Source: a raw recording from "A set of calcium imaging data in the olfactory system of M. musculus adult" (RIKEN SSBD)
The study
The authors use in vivo two-photon GCaMP imaging at several stages of the adult mouse olfactory system (sensory neuron cell bodies, their axon terminals in glomeruli, mitral/tufted cells) to compare activity during nasal airflow and during odors at several dilutions.

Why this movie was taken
It is one of many trials; this one tests an increase in nasal airflow (rates unknown), and a companion trial uses amyl acetate. The signal is inferred to come from mitral/tufted cell dendrites in olfactory bulb glomeruli; GCaMP (variant not recorded) brightens as calcium rises. Artificial sniffing runs at one cycle per 0.6 s (inferred). Stimulus times are not recorded; onset at about 43 s is inferred from sampled trials of the series, and the end is unknown. Both panels show the same 485 x 24 µm strip, 0.66 µm per pixel. Top: fluorescence, lightly smoothed. Bottom: dF/F against the mean of 36-41 s, 4 µm blur: black no change, red +30%, yellow +80%, white +150% or more, blue -25%, cyan -50%. There are 267 frames, 0.105 s apart, each the mean of 3 scans, covering 36.0-63.9 s of a 70 s recording. Detector offset is not subtracted, and motion and bleaching are not corrected.

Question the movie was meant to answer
Does glomerular calcium change when nasal airflow is increased, and if so where, when and in which direction?

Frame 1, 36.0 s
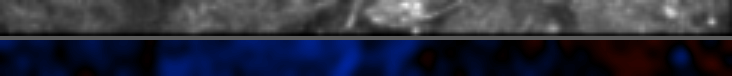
Mitral and tufted cells, the output neurons of the olfactory bulb, send apical dendrites into glomeruli, where axons of sensory neurons expressing the same odorant receptor excite them with glutamate. Periglomerular and short-axon cells, unlabelled here, shape that input through inhibition. The strip probably crosses several glomeruli: patches of fine GCaMP-filled neuropil are separated by darker gaps, and thin processes, probably dendrites, run beside a brighter tuft near the middle. That tuft's brightness could reflect more indicator or denser dendrites as much as higher resting calcium.

Many sensory neurons are known to respond to mechanical force as well as odor, so faster airflow could excite some glomeruli directly; it could also suppress others through lateral inhibition. This trial asks which happens, and where.

For now the network is in its pre-stimulus state, with artificial sniffing presumably still driving it every 0.6 s. Calcium sits modestly below its baseline mean in a stretch left of and into the bright tuft, close to the mean elsewhere, and slightly above it toward the right end. The low stretch begins sharply at a dark gap, as expected if dendrites sharing a glomerulus fluctuate together. One frame cannot separate sniff-locked modulation from slow spontaneous drift or slight tissue movement, and none of this is yet an airflow response.

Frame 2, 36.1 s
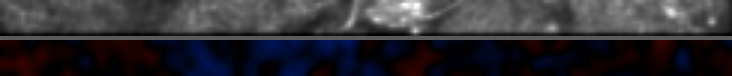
The mitral and tufted cell dendrites remain at pre-stimulus rest, and this interval shows only small fluctuations around baseline. Within about 0.1 s the tuft returns to its mean, while the stretch to its left recovers about half of its 9% deficit. The left end goes from slightly below to slightly above its mean, and the weak elevation near the right end shrinks by about 2%, which is within its frame-to-frame noise.

A brief calcium entry during the sniff cycle could produce a rise this fast, and the lead of the left end would then mean that its glomerulus is excited a little earlier. Tissue movement is the main alternative, particularly in depth, and might explain why the dip was deepest along the thin process beside the tuft. Sideways movement is a poor explanation, because the strip shifts by less than about 0.1 µm between frames. A sniff-driven signal would have to recur every 0.6 s.

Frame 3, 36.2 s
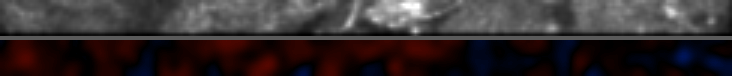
The dendrites are still at pre-stimulus rest, but the stretch left of and into the bright tuft has continued upward, from below baseline to slightly above it. GCaMP there has now risen over three consecutive frames, about 0.2 s, while the left end stays weakly elevated and the right third sits near or slightly below its mean.

A steady climb fits a sniff-driven calcium rise a little better than independent detection noise does: inhaled air could excite sensory neurons, whose glutamate release depolarizes the mitral and tufted cell tufts. The different behaviour on the right could then mean glomeruli differ in how strongly, or when, they follow the sniff. Still, the changes are weak and patchy, and slight tissue movement in depth could also brighten one part of the strip while dimming another. Recurrence of the low phase near 36.6 s would favour sniff coupling, though breathing- or sniff-linked movement could repeat too.

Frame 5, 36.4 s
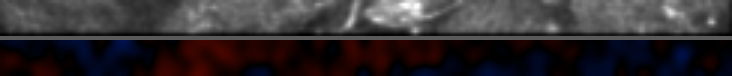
The mitral and tufted cell dendrites appear to pass the crest of a small pre-stimulus fluctuation. GCaMP in the stretch from the left-hand dark gap through the bright tuft climbs again to its highest and most continuous level at 36.3 s, still well under +30%, then begins to fall by 36.4 s, most clearly near the tuft. The neuropil just right of that gap stays elevated, while the left end drops from slightly above to patchily below baseline and the right third remains near or slightly below it.

About 0.3 s from low to crest matches half of a 0.6 s sniff cycle, so sniff-timed glutamate input followed by calcium clearance is plausible. The left end's earlier decline might mean its glomerulus follows the sniff at a different phase. However, the elevation at 36.3 s also spans the dim tissue beside the tuft, so it is not confined to one glomerulus; shared drive, out-of-focus neuropil or tissue movement could explain that. One half-cycle cannot establish a rhythm.

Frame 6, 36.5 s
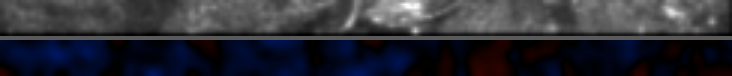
The mitral and tufted cell dendrites are still at pre-stimulus rest, and the small fluctuation has swung back below baseline. GCaMP from the left end through most of the bright tuft goes from mixed or slightly raised to 3-5% below its mean in about 0.1 s. A patch of neuropil just right of the tuft rises by about 2%, and the right end stays mixed.

The low phase returns about 0.5 s after the first, close to the 0.6 s sniff cycle, so rhythmic glutamate input remains plausible. The middle has lost about 11% over 0.2 s since its crest; a fast indicator could follow that, since GCaMP6f decays in about 150 ms in cortical neurons in vivo [PMC7378796], though the variant here is unknown. The right third does not follow the swing and the tissue hardly moves sideways, so glomeruli differing in sniff drive explain the pattern better than whole-strip movement does. A small local shift in depth is still possible, and one cycle cannot establish a rhythm.

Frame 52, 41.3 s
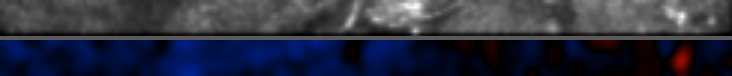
The dendrites now show a clear pre-stimulus rhythm that differs between probable glomeruli. Since the start of the recording, GCaMP left of and within the tuft has cycled every 0.60 s, matching the artificial sniff, by about 8% either side of its mean. The left end cycles more weakly, by about 3%, and peaks just under 0.1 s earlier; the right third shows almost none. This repetition, the sharp change at the left dark gap and the lead of the left end fit sniff-driven glutamate reaching glomeruli with different strength and delay. GCaMP6f signals in tufted cells, and less often in mitral cells, lock to the sniff in the same way [PMC7378796]. Sideways movement is too small to produce the rhythm, although movement in depth is not measured.

Something slower has been added near the right end: from about 40 s one small site beside a bright spot climbs over roughly a second to about 20% above its mean and stays there, ignoring the rhythm. Spontaneous calcium entry into one dendrite or cell could do this, but the bright structure has also changed shape, so local drift bringing it into focus is as likely. It precedes the inferred airflow onset near 43 s.

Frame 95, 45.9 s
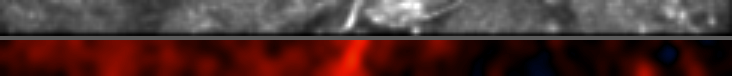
The mitral and tufted cell dendrites have been through the peak of a probable airflow response and are now declining. At about 43.35 s GCaMP jumped abruptly: within 0.2-0.3 s the left end, middle and tuft were about 25-35% above their means and the thin process nearly 50%. The level held until about 44.3 s, still modulated by each sniff, and had halved by about 45 s. Stronger airflow could excite sensory neurons mechanically and so raise glutamate drive; in earlier imaging about half of all glomeruli responded to airflow [PMC13116878]. Sensory neuron adaptation or inhibition of their terminals could explain the decline.

The right third also rose, but only by 15-19%, without clear sniff modulation, and had lost half of that within a second. The onset was therefore strip-wide but graded. A bright spot near the right end lit up in the same frames, by up to about 55%, so it is probably a responding process rather than drift. The strip moved sideways by less than about 0.2 µm, too little to brighten every region at once, although a shift in depth is not excluded.

By 45.9 s the left end, middle and tuft cycle between roughly baseline and +10-20%. The thin process stays highest at every phase, and the left end again starts rising while the middle is still falling.

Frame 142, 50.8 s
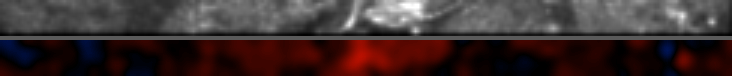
The mitral and tufted cell dendrites have lost the raised calcium of the airflow response in most places, and mainly the sniff rhythm remains. The left end, middle and tuft returned to about their pre-stimulus means by 46.5-47 s and have since cycled around them. At 50.5-50.8 s the middle climbs from about -6% to +6% and the tuft from baseline to +13%, slightly ahead of the middle, while the left end varies by only a few percent and the right third stays near its mean.

Sensory neuron adaptation, or periglomerular inhibition of their terminals, could explain a fall to baseline in about three seconds. For odors, habituation of glomerular signals after a 30 s stimulus has been traced to sensory neurons [PMC4585128]. Airflow may simply have returned to normal, but in the companion odor trial calcium is still raised at this time, so the stimulus is probably still on. Bleaching alone should not follow such a course or spare the right third.

The thin process is the exception: it still cycles around a level about 11% above its mean, so its cell may adapt less, although a small focus shift could contribute. At the right end, adjacent raised and lowered spots persist through every phase, favouring a local change of focus or shape over local excitation and inhibition.

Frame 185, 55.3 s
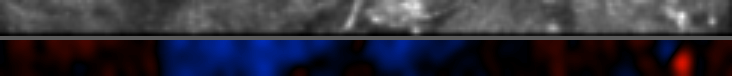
The mitral and tufted cell dendrites in the middle of the strip have dropped below their pre-stimulus level. The change came at about 53.3 s, within roughly one sniff: the middle went from cycling around its mean to cycling around -9%, between about -15% and baseline. The tuft followed more weakly, to about -4%, and its crest is now only marginally positive. The left end and right third did not change. The thin process fell by about half but is not yet back to its pre-stimulus level: its crests still reach about +13% at 55 s, and its low points near zero remain above its pre-stimulus lows.

Sensory neuron adaptation, presynaptic inhibition or after-hyperpolarization could lower calcium while airflow is still raised, but all would be expected to act more gradually than this step. Uniform bleaching does not fit, because neighbouring regions were spared. The tissue did not move sideways, but a focal shift could contribute: the raised spot at the right end grew stronger over the same seconds.

The left end brightens as the middle dims, with a sharp change at the gap, so its glomerulus still runs ahead in the sniff cycle. Whether airflow has ended remains unknown.

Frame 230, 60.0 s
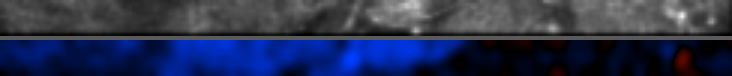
The mitral and tufted cell dendrites have fallen abruptly into a deep undershoot and are now partly out of its lowest phase. Between about 55.6 and 56.4 s the middle dropped from around -9% to -20%, the tuft from -4% to -17%, and the thin process lost its remaining elevation, going from +5% to about -17%. The low lasted until about 58.3 s. By 60.0 s the middle cycles between about -9% and -19%, so the rhythm persists around a lower level. The left end slid only to about -8%, and the right third stays near its mean, with a sharp boundary just beyond the tuft.

The most likely cause is loss of sniff-driven glutamate input as airflow returned to its slower rate, leaving adapted sensory neurons or inhibited terminals. In the companion trial the odor response also ends abruptly, about half a second earlier, and is followed by an undershoot in the same places, so 55-56 s is probably the end of the stimulus. The depth follows the strength of the pre-stimulus rhythm more closely than the size of the airflow rise: the left end rose as much as the middle but fell far less. Dendrites with more ongoing sniff drive may simply have more calcium to lose.

Bleaching cannot produce so sudden a fall. The strip did not shift sideways, but tilted movement in depth could still add to it.

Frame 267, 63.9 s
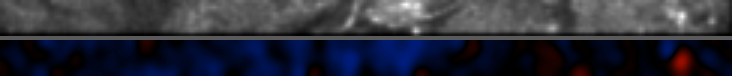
The mitral and tufted cell dendrites remain in a steady undershoot, with little further recovery in the middle of the strip. GCaMP there averages about 14% below its pre-stimulus mean and still follows the sniff, from about -18% at 63.6-63.7 s to -6% by 63.9 s, so the shallower deficit than at 60.0 s mostly reflects sniff phase. The tuft stays lowered throughout, while the left end comes to within about 3% of its mean and does so while the middle is still at its low. That timing difference again fits glomeruli receiving sniff-driven glutamate at different phases. The thin process dims and brightens with its neighbours, as expected of calcium in a dendrite; rhythmic movement in depth cannot be excluded.

A lasting deficit could reflect adapted sensory neurons, presynaptic inhibition or slow drift. The persistent raised spot at the right end, stronger again and ignoring the rhythm, favours some local drift, but the rest of the right third is unchanged. Overall, calcium rose transiently and strongly from the left end through the tuft, and only briefly and weakly in the right third; this single trial cannot confirm airflow as the cause.

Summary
Mitral and tufted cell dendrites receive glutamate from sensory neuron axons in glomeruli, where local interneurons adjust that input. Before the stimulus, GCaMP cycled every 0.60 s, matching the inferred sniff: by about 8% either side of the mean in the middle stretch and tuft, 3% at the left end, and hardly at all in the right third. At about 43.35 s calcium jumped along the whole strip within 0.2-0.3 s, to about +30% on the left, in the middle and in the tuft, nearly +50% in the thin process, and only +15-19% in the right third. It held for about a second, halved by 45 s and was near baseline by 46.5-47 s, except in the thin process, which stayed about 11% up.

From 47 to 53 s mainly the rhythm remained. The middle then stepped down to about -9% near 53.3 s. At 55.6-56.4 s the middle, tuft and thin process fell together to about -17 to -20%, with little change on the right. The low lasted until about 58.3 s; the middle then partly recovered and held near -14% to the end.

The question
The movie largely answers this. Calcium changed in both directions: a transient rise from 43.35 to about 46.5 s, large from the left end through the tuft and brief and small in the right third, then a fall below baseline in the middle and tuft from 53.3 s, deepest after 55.6 s. The rise fits the inferred onset near 43 s. The companion odor trial starts at the same time and its response collapses from about 55.1 s, so the sharp fall here probably marks the end of raised airflow, although that time is unrecorded.

Sideways movement was mostly below 0.2 µm and cannot explain these changes, and bleaching cannot explain abrupt steps or a flat right third. Movement in depth was not measured, and one trial cannot establish cause.

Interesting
1. The response faded within three seconds while the stimulus was probably still on, then undershot when it probably ended, so these dendrites may report changes in airflow more than its level. The undershoot was deepest where the pre-stimulus sniff rhythm was strongest, and the odor trial gave almost the same map, which suggests loss of ongoing sniff drive. Confidence is high for the time course and moderate for the cause; the 53.3 s step is unexplained. Vary airflow duration, log its timing and image sensory terminals to locate the adaptation.

2. The left end led the middle by about 0.09 s before the stimulus and 0.14 s during 47-53 s of this trial, but lagged by about 0.04 s during the odor. Glomeruli may therefore follow airflow with different delays that an odor rearranges. Confidence is moderate, with one trial of each. Average by logged sniff phase alongside a calcium-insensitive red marker, and change sniff rate.

3. Neuropil at the right end rose only briefly by 19% with airflow but by about 110% with amyl acetate, so it is labelled and innervated and is probably just weakly sensitive to airflow. The neuropil between it and the tuft rose little to either, so its weak airflow response cannot be interpreted. Confidence is moderate. Repeat graded airflow and map the receptor identities of responsive and spared glomeruli.

